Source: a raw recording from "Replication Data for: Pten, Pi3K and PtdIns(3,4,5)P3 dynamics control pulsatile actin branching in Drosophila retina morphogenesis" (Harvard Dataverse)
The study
The authors film living Drosophila retinas (pupal, inferred; exact age not recorded) and compare wild-type eyes with pten3, Pi3K21B and Rac1 Rac2 mutants, Rac1 overexpression and Pi3K-CAAX clones, using reporters of junctions, F-actin, myosin II and signalling proteins. Pi3K makes PIP3; Pten removes it.

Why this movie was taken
It is one of several junction recordings of pten3 mutant eyes (EGUF method), for comparison with wild-type and Pi3K21B mutant eyes. Grey is alpha-Catenin::Venus, marking adherens junctions, in one face-on panel. In general, each ommatidium has four cone cells inside two primary pigment cells, surrounded by lattice cells and bristles. There are 60 frames 61.6 s apart, 0 to 60.5 min; time 0 is the first deposited frame. Recorded scale 0.127 µm per pixel. No stimulus is recorded. Frames are z-aligned, smoothed, projected, drift-corrected (black margins are padding) and processed with Stack Correction, which may alter brightness. The slab is thin and the eye curved, so changes in visible area or brightness can reflect focus drift or bleaching.

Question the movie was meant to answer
How do cell contacts and cell shapes behave over about an hour in a retina lacking normal Pten function, compared with wild type?

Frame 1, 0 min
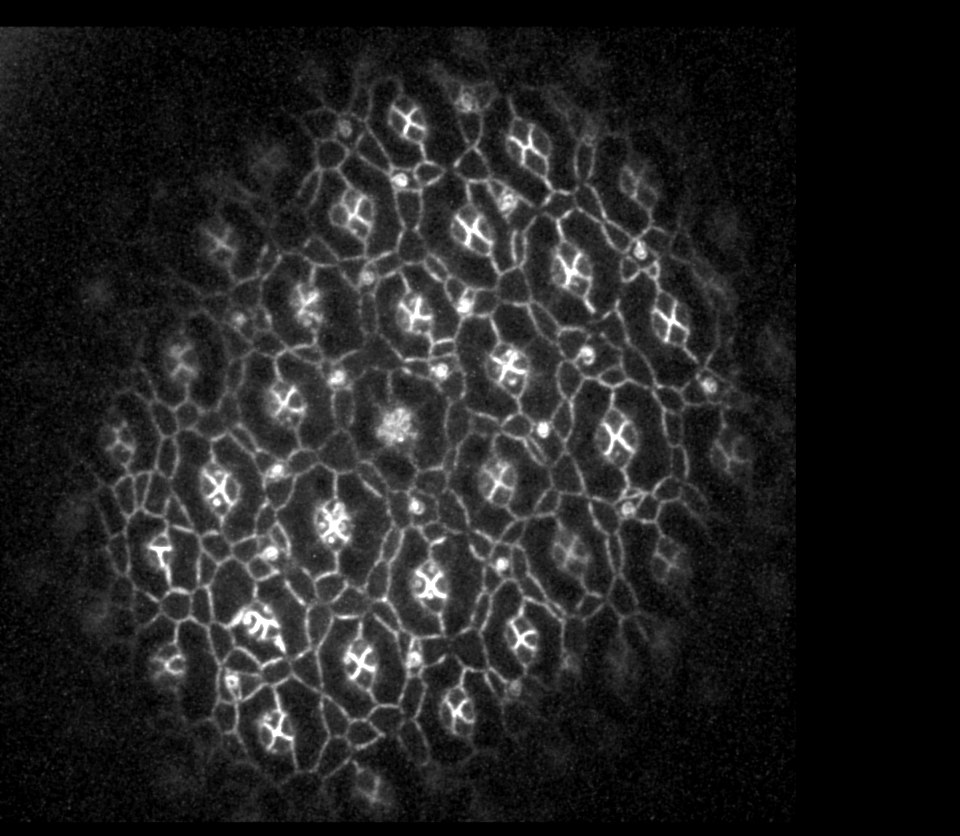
This pupal retina is an epithelium in which adherens junctions hold the cells together while actomyosin pulls on them and actin assembly pushes contacts outward. α-Catenin couples cadherin complexes to F-actin, so its Venus tag outlines the cell apices. In other work on this tissue, lattice cell contacts repeatedly shorten and lengthen as the cells narrow into a regular lattice. Pi3K makes PIP3, which can promote Rac-driven branched actin. Pten removes PIP3, so these pten3 cells probably carry excess, and the movie asks whether that alters how contacts lengthen, contract or exchange neighbours.

At the start, the basic cell types are in place. Most in-focus ommatidia have four cone cells meeting at strongly labelled, X-like junctions, inside two large primary cells joined by seams above and below the cluster, as in wild type [PMC2737617]. Compact, intensely labelled bristle apices sit between ommatidia. The lattice is continuous but uneven: some cells are narrow strips with closely paired edges, others broad polygons, so it has not settled into uniform thin walls. Two neighbouring ommatidia near the lower left depart from the four-cell pattern: one has contorted cone-region junctions, and the one up and to its left has three arms meeting instead of an X, as if it held three cone cells. These are possibly patterning defects. Irregularity could reflect pten loss, developmental age or both. Fading toward the edge follows the eye's curvature, and a single frame cannot reveal contact dynamics.

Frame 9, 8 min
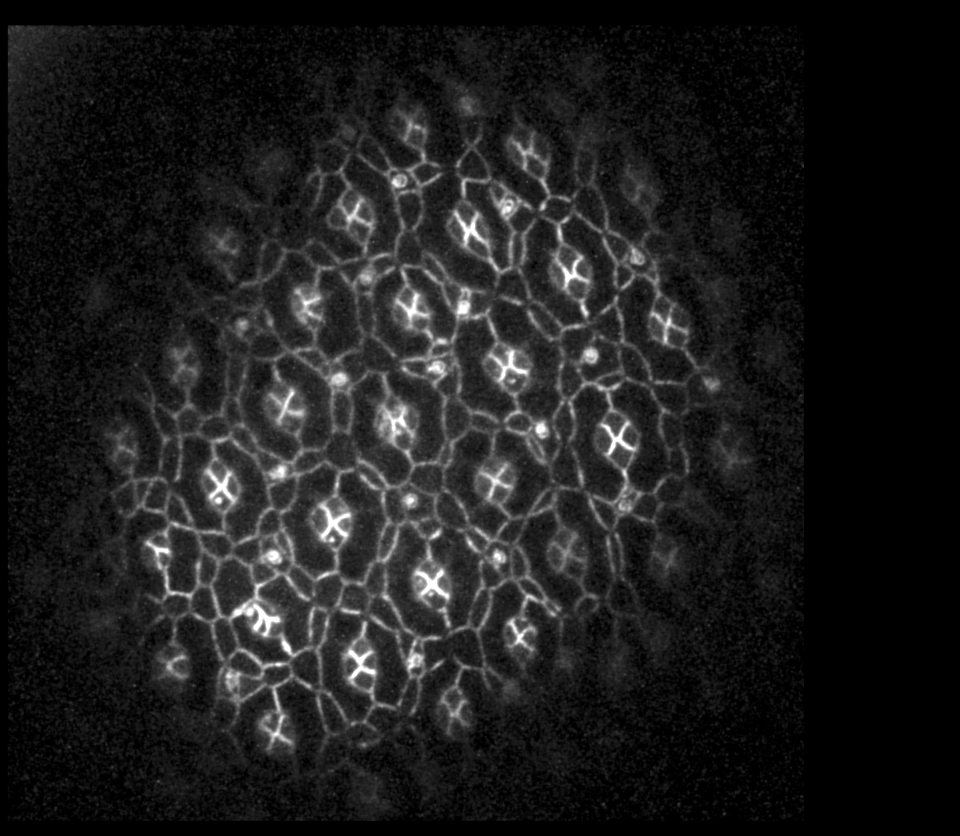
The lattice remodels locally over these 8 minutes while the overall cell arrangement holds. Two small lattice cells between neighbouring ommatidia in the lower centre both expand, each apex gaining about a third in area or more, and the contact they share swings from oblique to nearly upright, so the pair becomes squarer. Just below the contorted ommatidium, a small lattice apex that is already open and oval at the start becomes more angular as its edge against that ommatidium lengthens. Probably actin assembly is pushing some contacts outward while actomyosin tension shortens others, but α-Catenin shows neither force directly, and I can't confirm a neighbour exchange.

In contrast, the cone cells keep their X-shaped contacts, and the contorted cluster stays contorted, which supports a stable patterning defect over a passing deformation. The central ommatidium changes from mottled signal to distinct cone junctions as outlying ommatidia fade, most simply a focus shift across the curved eye, not junction assembly or loss. Without the wild-type comparison, none of this can be assigned to pten loss.

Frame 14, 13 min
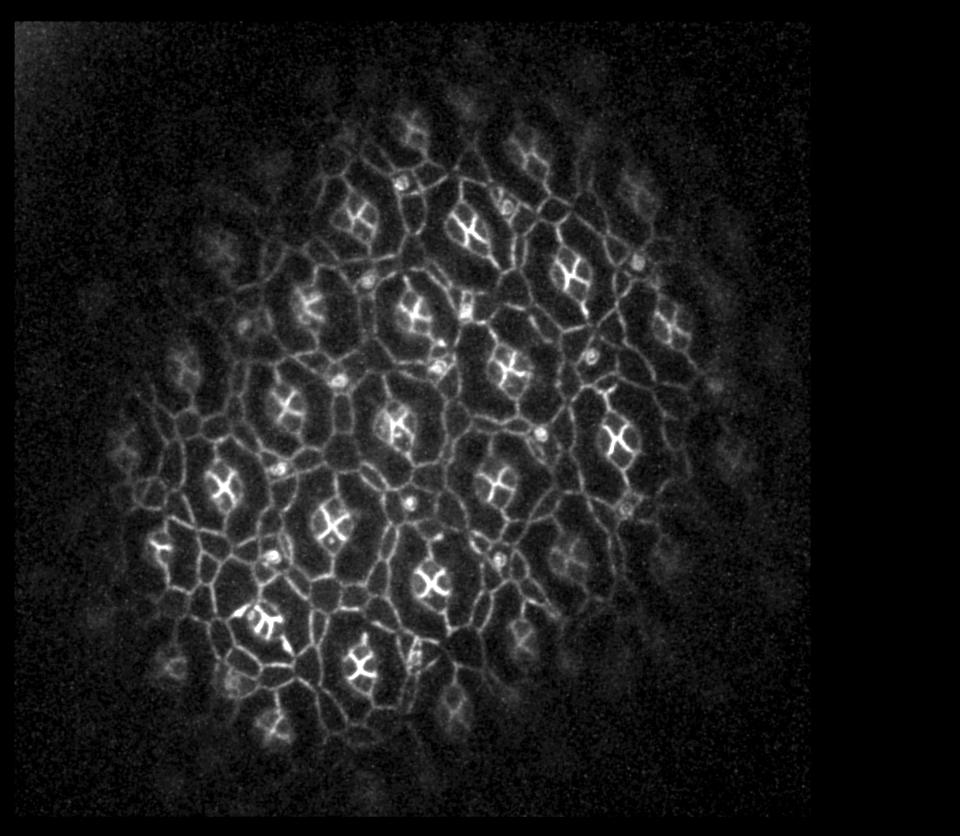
The lattice keeps adjusting individual contacts over these 5 minutes while the overall cell arrangement persists. Beside the bristle just above and right of the ommatidium right of centre, a small, rounded lattice apex at 8 minutes is flattened by 13, its facing edges nearly merging. Above the next ommatidium to the right, a slim, lens-like lattice apex stays open at nearly the same area, but its lower margin, where it meets the seam between the primary cells, changes from a cup to a bright, lopsided Y. Actomyosin contraction probably helps flatten the first apex, but pushing by neighbours or a slight focus change could contribute, and neither case shows a completed neighbour exchange.

By contrast, the squarish lattice cells between ommatidia in the lower centre keep the edge between them, and their earlier expansion levels off, suggesting that contact is stable for now. Cone cells retain their X-shaped contacts and the contorted cluster its abnormal pattern, so remodelling is mostly in the lattice. Whether the flattened apex re-expands will test for pulsing; the effect of losing Pten still needs the wild-type comparison.

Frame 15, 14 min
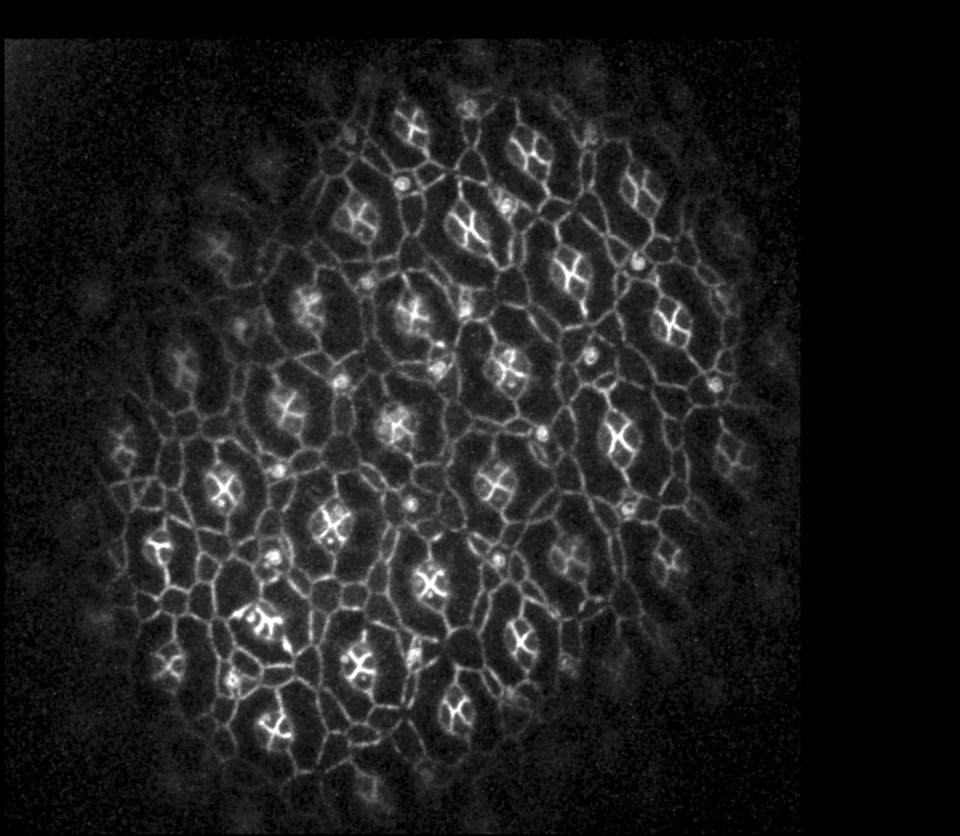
The lattice shows no clear remodelling in this minute. The squarish cells in the lower centre keep their shared edge, the paired edges of narrow strip cells stay closely spaced, and the contorted cluster keeps its abnormal contacts. Any contact-length changes here are too small to separate from measurement noise, so one minute is probably too short to show the slower adjustments noted earlier.

Outlying ommatidia and bristles sharpen together around much of the eye, including the bristle below the contorted cluster. This is best read as the projected slab now reaching deeper on the curved eye, not as junction assembly. As they appear, the central cone cells turn mottled again, reversing the change at 8 minutes and strengthening the focus explanation given then. More cone cells also show small α-Catenin spots, though some were already visible at 13 minutes. These may lie just below the junctions, perhaps in deeper contacts or vesicles, and cannot be taken as newly formed.

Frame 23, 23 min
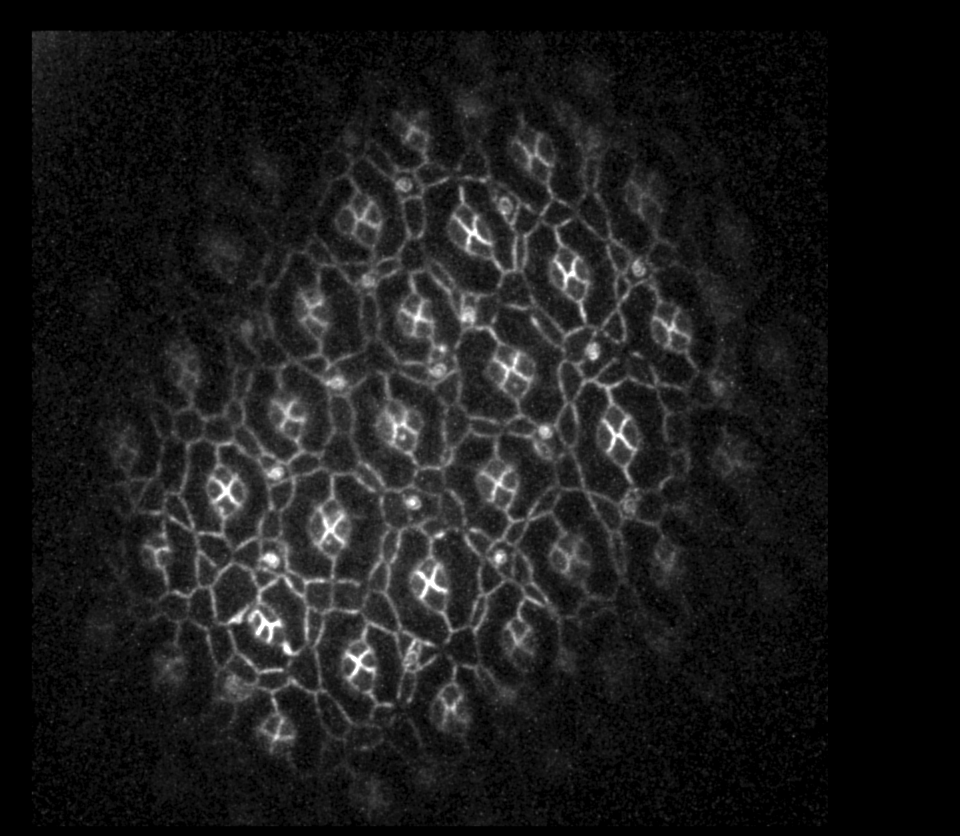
The lattice keeps reshaping cells, some shrinking while others expand, without visibly completing a neighbour exchange. In the lower centre, the paired squarish cells gradually become a ladder-like pair of boxy apices. Their shared edge persists while the edges facing the ommatidia above and below straighten and run more nearly parallel, and the left-hand apex loses about a quarter of its area, mostly after 17 minutes. Straighter edges suggest rising tension along those contacts, probably from actomyosin, although stretching by adjacent pigment cells could do the same. To their lower right, beyond the next ommatidium, a broad polygonal lattice apex also narrows by about a quarter, its corners drawn together. Meanwhile the slim lens-shaped apex above the ommatidium to the right of centre, where the primary-cell seam ends in a Y, does the opposite: from about 18 minutes its far edge bows away from the seam and its area roughly doubles by 23. Opposite changes in different parts of the lattice at the same time fit local control of contraction better than a tissue-wide pull or a uniform focus effect.

Cone cells keep their X-shaped contacts, and the contorted cluster its abnormal ones. Outlying ommatidia and bristles fade together, consistent with a shallower focus. As this happens, α-Catenin spots disappear from several mid-field cone groups but one becomes clear in the central group, supporting a position just below the junctions rather than spot turnover.

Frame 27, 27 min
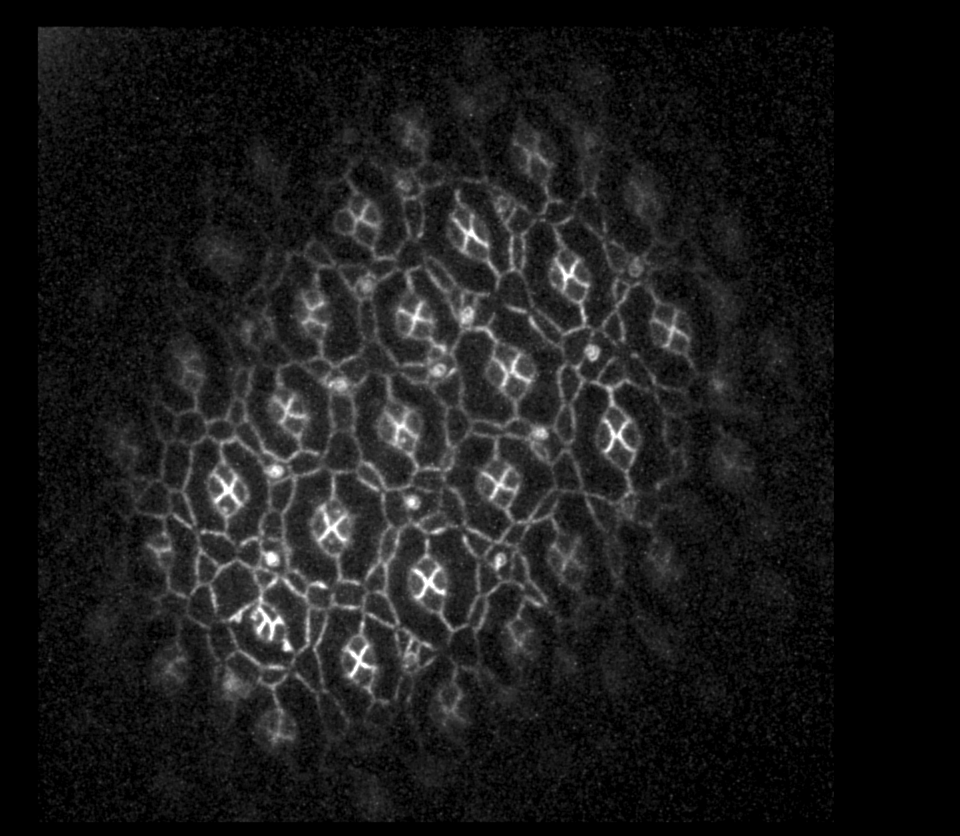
The lattice keeps narrowing in one place and holds in others over these 4 minutes, again without a clear neighbour exchange. In the lower centre, the left-hand apex of the ladder-like pair continues the shrinkage it was already undergoing, losing roughly another fifth of its area; it still looks boxy for about two minutes, then smaller and rounder by 26 to 27 minutes. The nearly parallel edges facing the ommatidia above and below now bend at the corners. The cells keep their shared edge, so the contact survives while its surroundings change. A continuous decline fits contraction of this apex at least as well as a loss of pull from adjacent pigment cells; α-Catenin cannot distinguish them. The straight edges at 23 minutes were therefore a passing stage, and one such change does not establish regular pulsing. The lens-shaped apex above the ommatidium to the right of centre stays broad.

Cone cells hold their X-shaped contacts and the contorted cluster keeps its defect, so these junctions remain more stable than the lattice. Peripheral ommatidia and bristles fade together, which still fits shallower focus, possibly with bleaching, better than junction loss.

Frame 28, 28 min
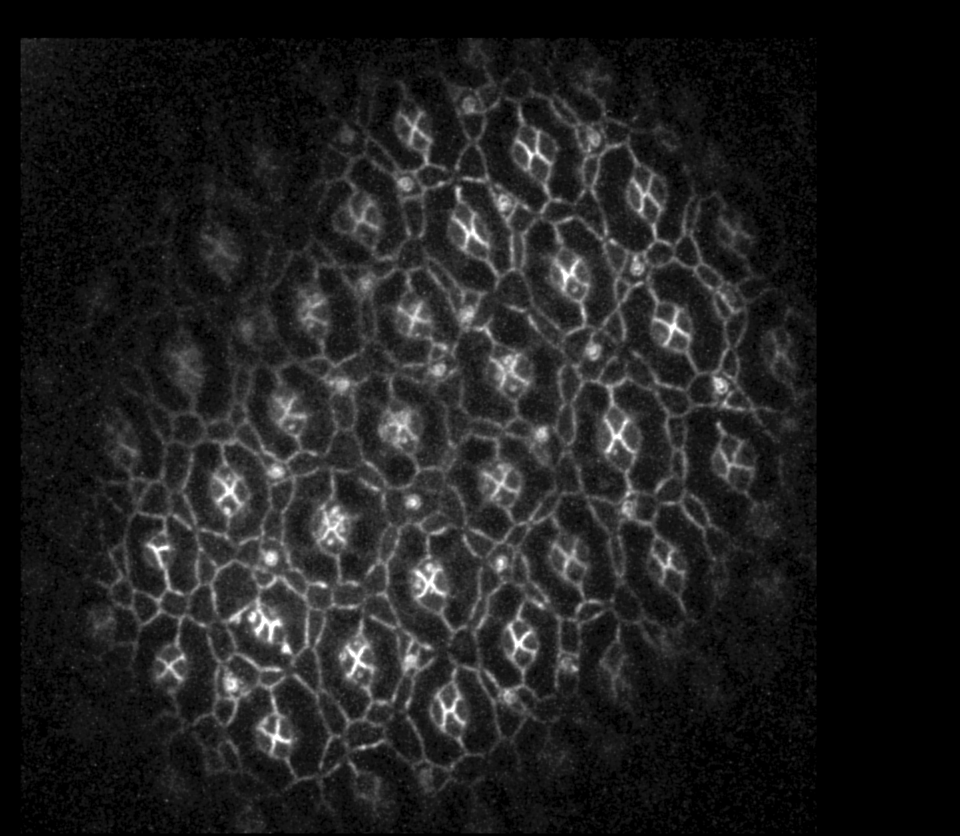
The lattice shows no convincing remodelling in this minute. In the lower centre, the smaller, rounder apex and its boxy neighbour keep their shared edge and nearly the same outlines despite an abrupt focus change, which makes the rounding seen by 27 minutes more likely to be a real shape change.

Whole ommatidia and bristles around the lower and right margins sharpen together, too quickly and broadly for junction assembly. The slab has probably moved deeper, as at 14 minutes, so focus rather than bleaching explains most of the preceding fade. Several mid-field cone groups simultaneously regain α-Catenin spots around their persisting X-shaped contacts, again supporting structures just below the junctions.

Most newly sharp cone groups have the usual four-cell pattern, so the contorted cluster is not typical of this eye. The ommatidium up and to its left, however, regains a sharp three-armed contact rather than an X, unchanged from the start, so it is probably a second patterning defect. The one directly to the cluster's left is only a blurred streak and cannot be judged.

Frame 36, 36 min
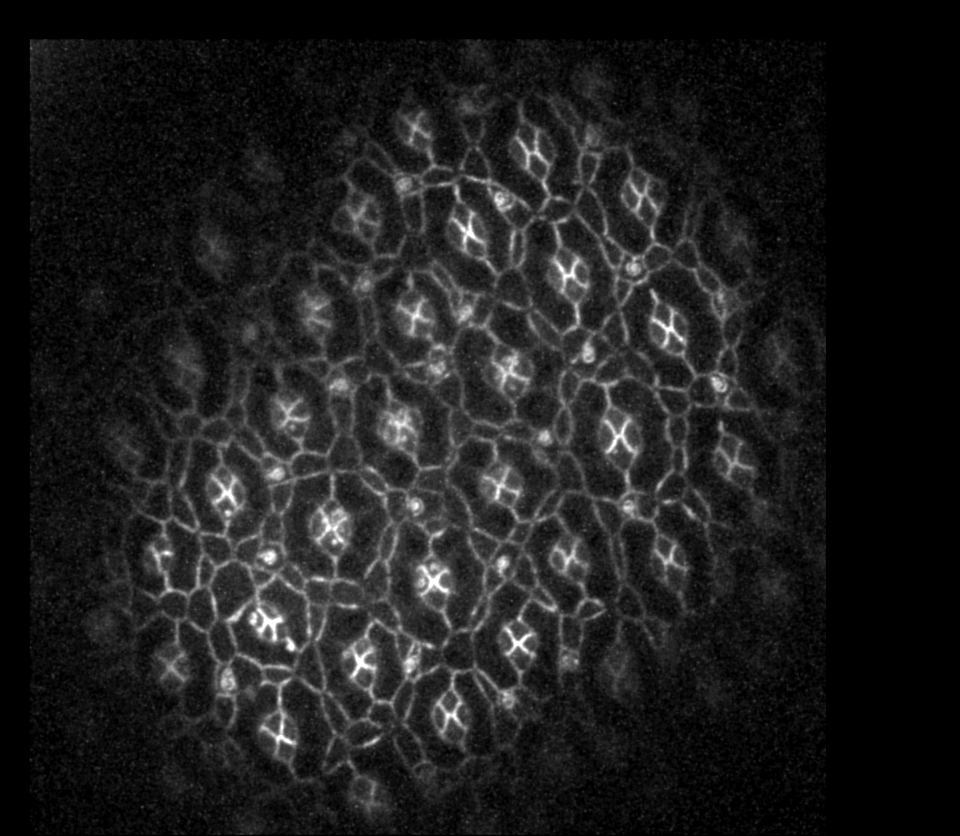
The lattice partly rebuilds a shape it had just lost, the clearest sign so far that these apices fluctuate rather than narrow steadily. In the lower centre, the left-hand cell of the ladder-like pair is small and rounded at 28 minutes and smallest at about 31 to 33. From then it becomes boxier and regains about a fifth of its area, and by 36 the pair's edges facing the ommatidia above and below again run more nearly parallel, with the shared edge intact. Renewed tension along those edges, probably from actomyosin, or relaxation of the rounded apex could restore this geometry. One boxy–round–boxy sequence does not establish a regular pulse.

The lens-shaped apex above the ommatidium to the right of centre broadens by about another quarter, so two separate lattice cells enlarge in this interval. Toward the lower right, between two ommatidia, a small lens-shaped apex that is already open at 28 minutes stays open and looks somewhat fuller by 36. Cone cells keep their contacts and the contorted cluster its defect. The ommatidium to its left fades, so its cone pattern stays unresolved. Side ommatidia dim gradually, fitting a drifting or tilted slab better than bleaching alone.

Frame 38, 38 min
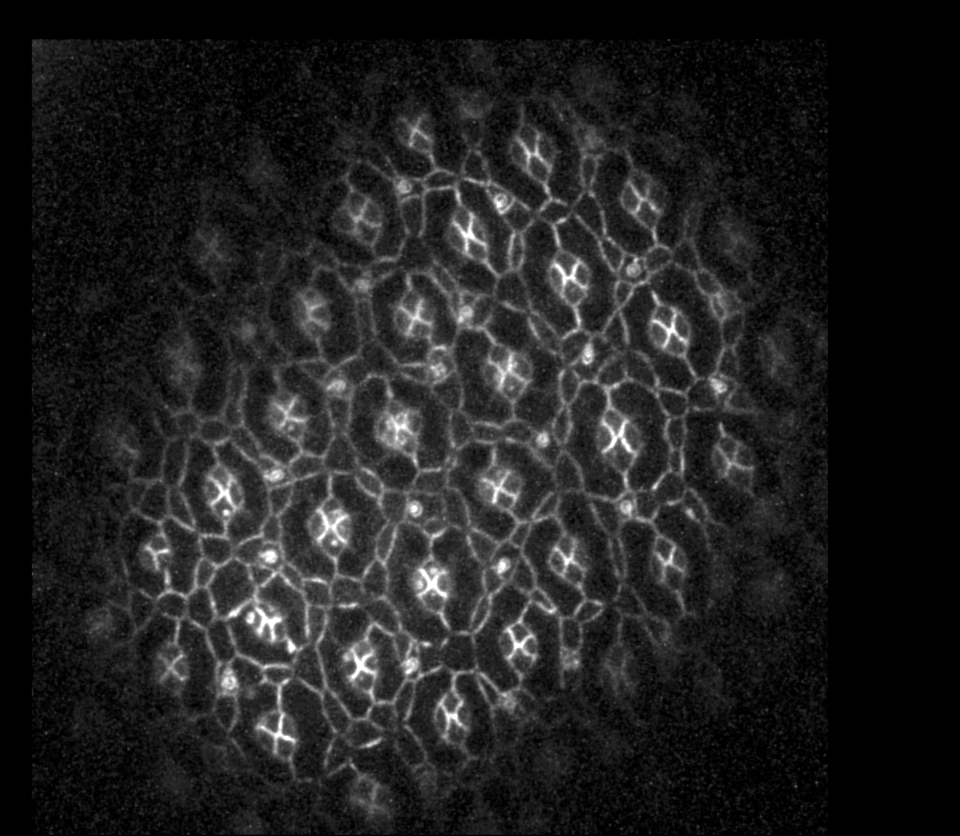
The lattice holds the shape it had rebuilt by 36 minutes, so this is a pause rather than a new step of remodelling. In the lower centre, both cells of the ladder-like pair stay boxy and keep their shared edge; the left-hand apex shows no clear return to its rounded state. The small lens-shaped apex toward the lower right also stays open, perhaps slightly narrower, as it has been since at least 28 minutes, so it is a persistent lattice cell rather than a momentary focus effect. Pushing and contractile forces on these contacts may be nearly balanced for now, or any change over two minutes may be too small to resolve.

Cone cells keep their X-shaped contacts and the contorted cluster its defect. Up and to its left, another ommatidium still shows a three-armed contact rather than a full X, keeping a second patterning defect plausible, although its position near the focal margin leaves an incomplete view possible.

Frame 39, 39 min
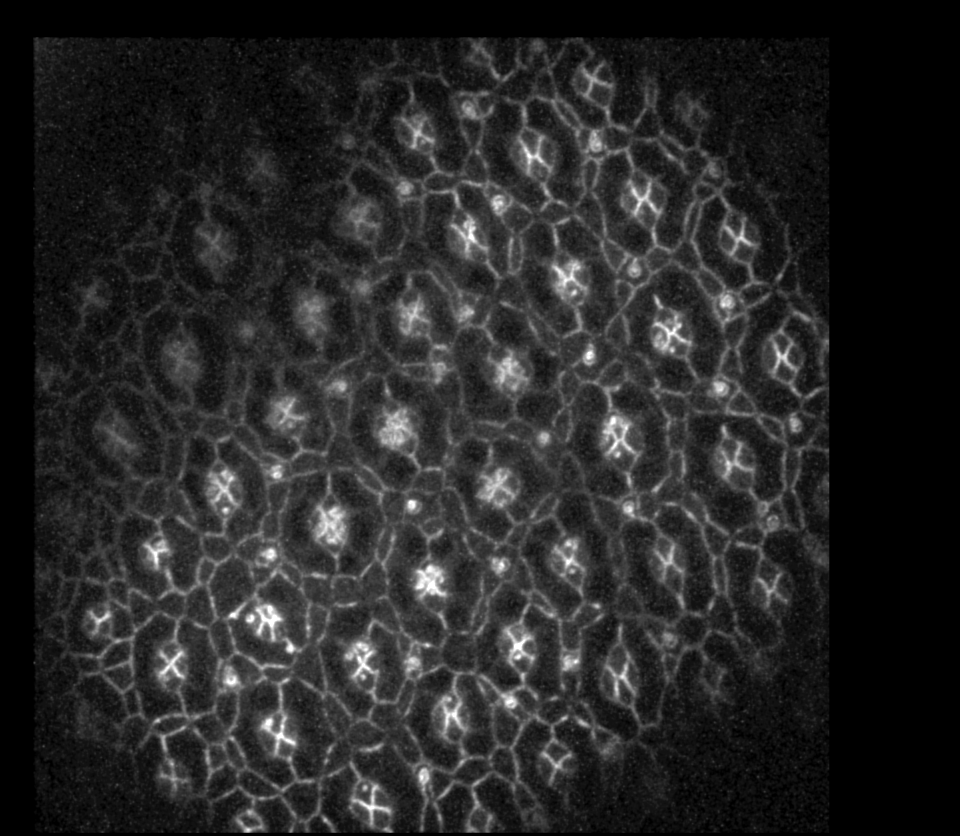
The lattice does not clearly remodel in this minute. The lower-centre pair stays boxy with its shared edge intact, and the small lens-shaped apex toward the lower right is still there. Because both survive an abrupt change of focal depth, the shapes seen at 36 to 38 minutes are more likely real than focus effects, although outlines drawn at different depths are too coarse a basis for comparing cell size across this step.

Whole ommatidia and bristles sharpen around much of the margin while the central cone groups turn mottled and several others regain α-Catenin spots. This third sudden change of the same kind, after 14 and 28 minutes, fits the slab moving deeper; junctions would not assemble across so many cells at once, and the spots again appear to lie below the main contacts.

The contorted cluster keeps its defect. The ommatidium up and to its left still shows a three-armed contact at this new depth, which strengthens the case for a second patterning defect. The ommatidium directly left of the cluster comes into focus for the first time and also shows three thick arms rather than an X, while the one to the lower left has an ordinary X. That suggests a third affected ommatidium in the same small patch, with most newly visible cone groups elsewhere regular.

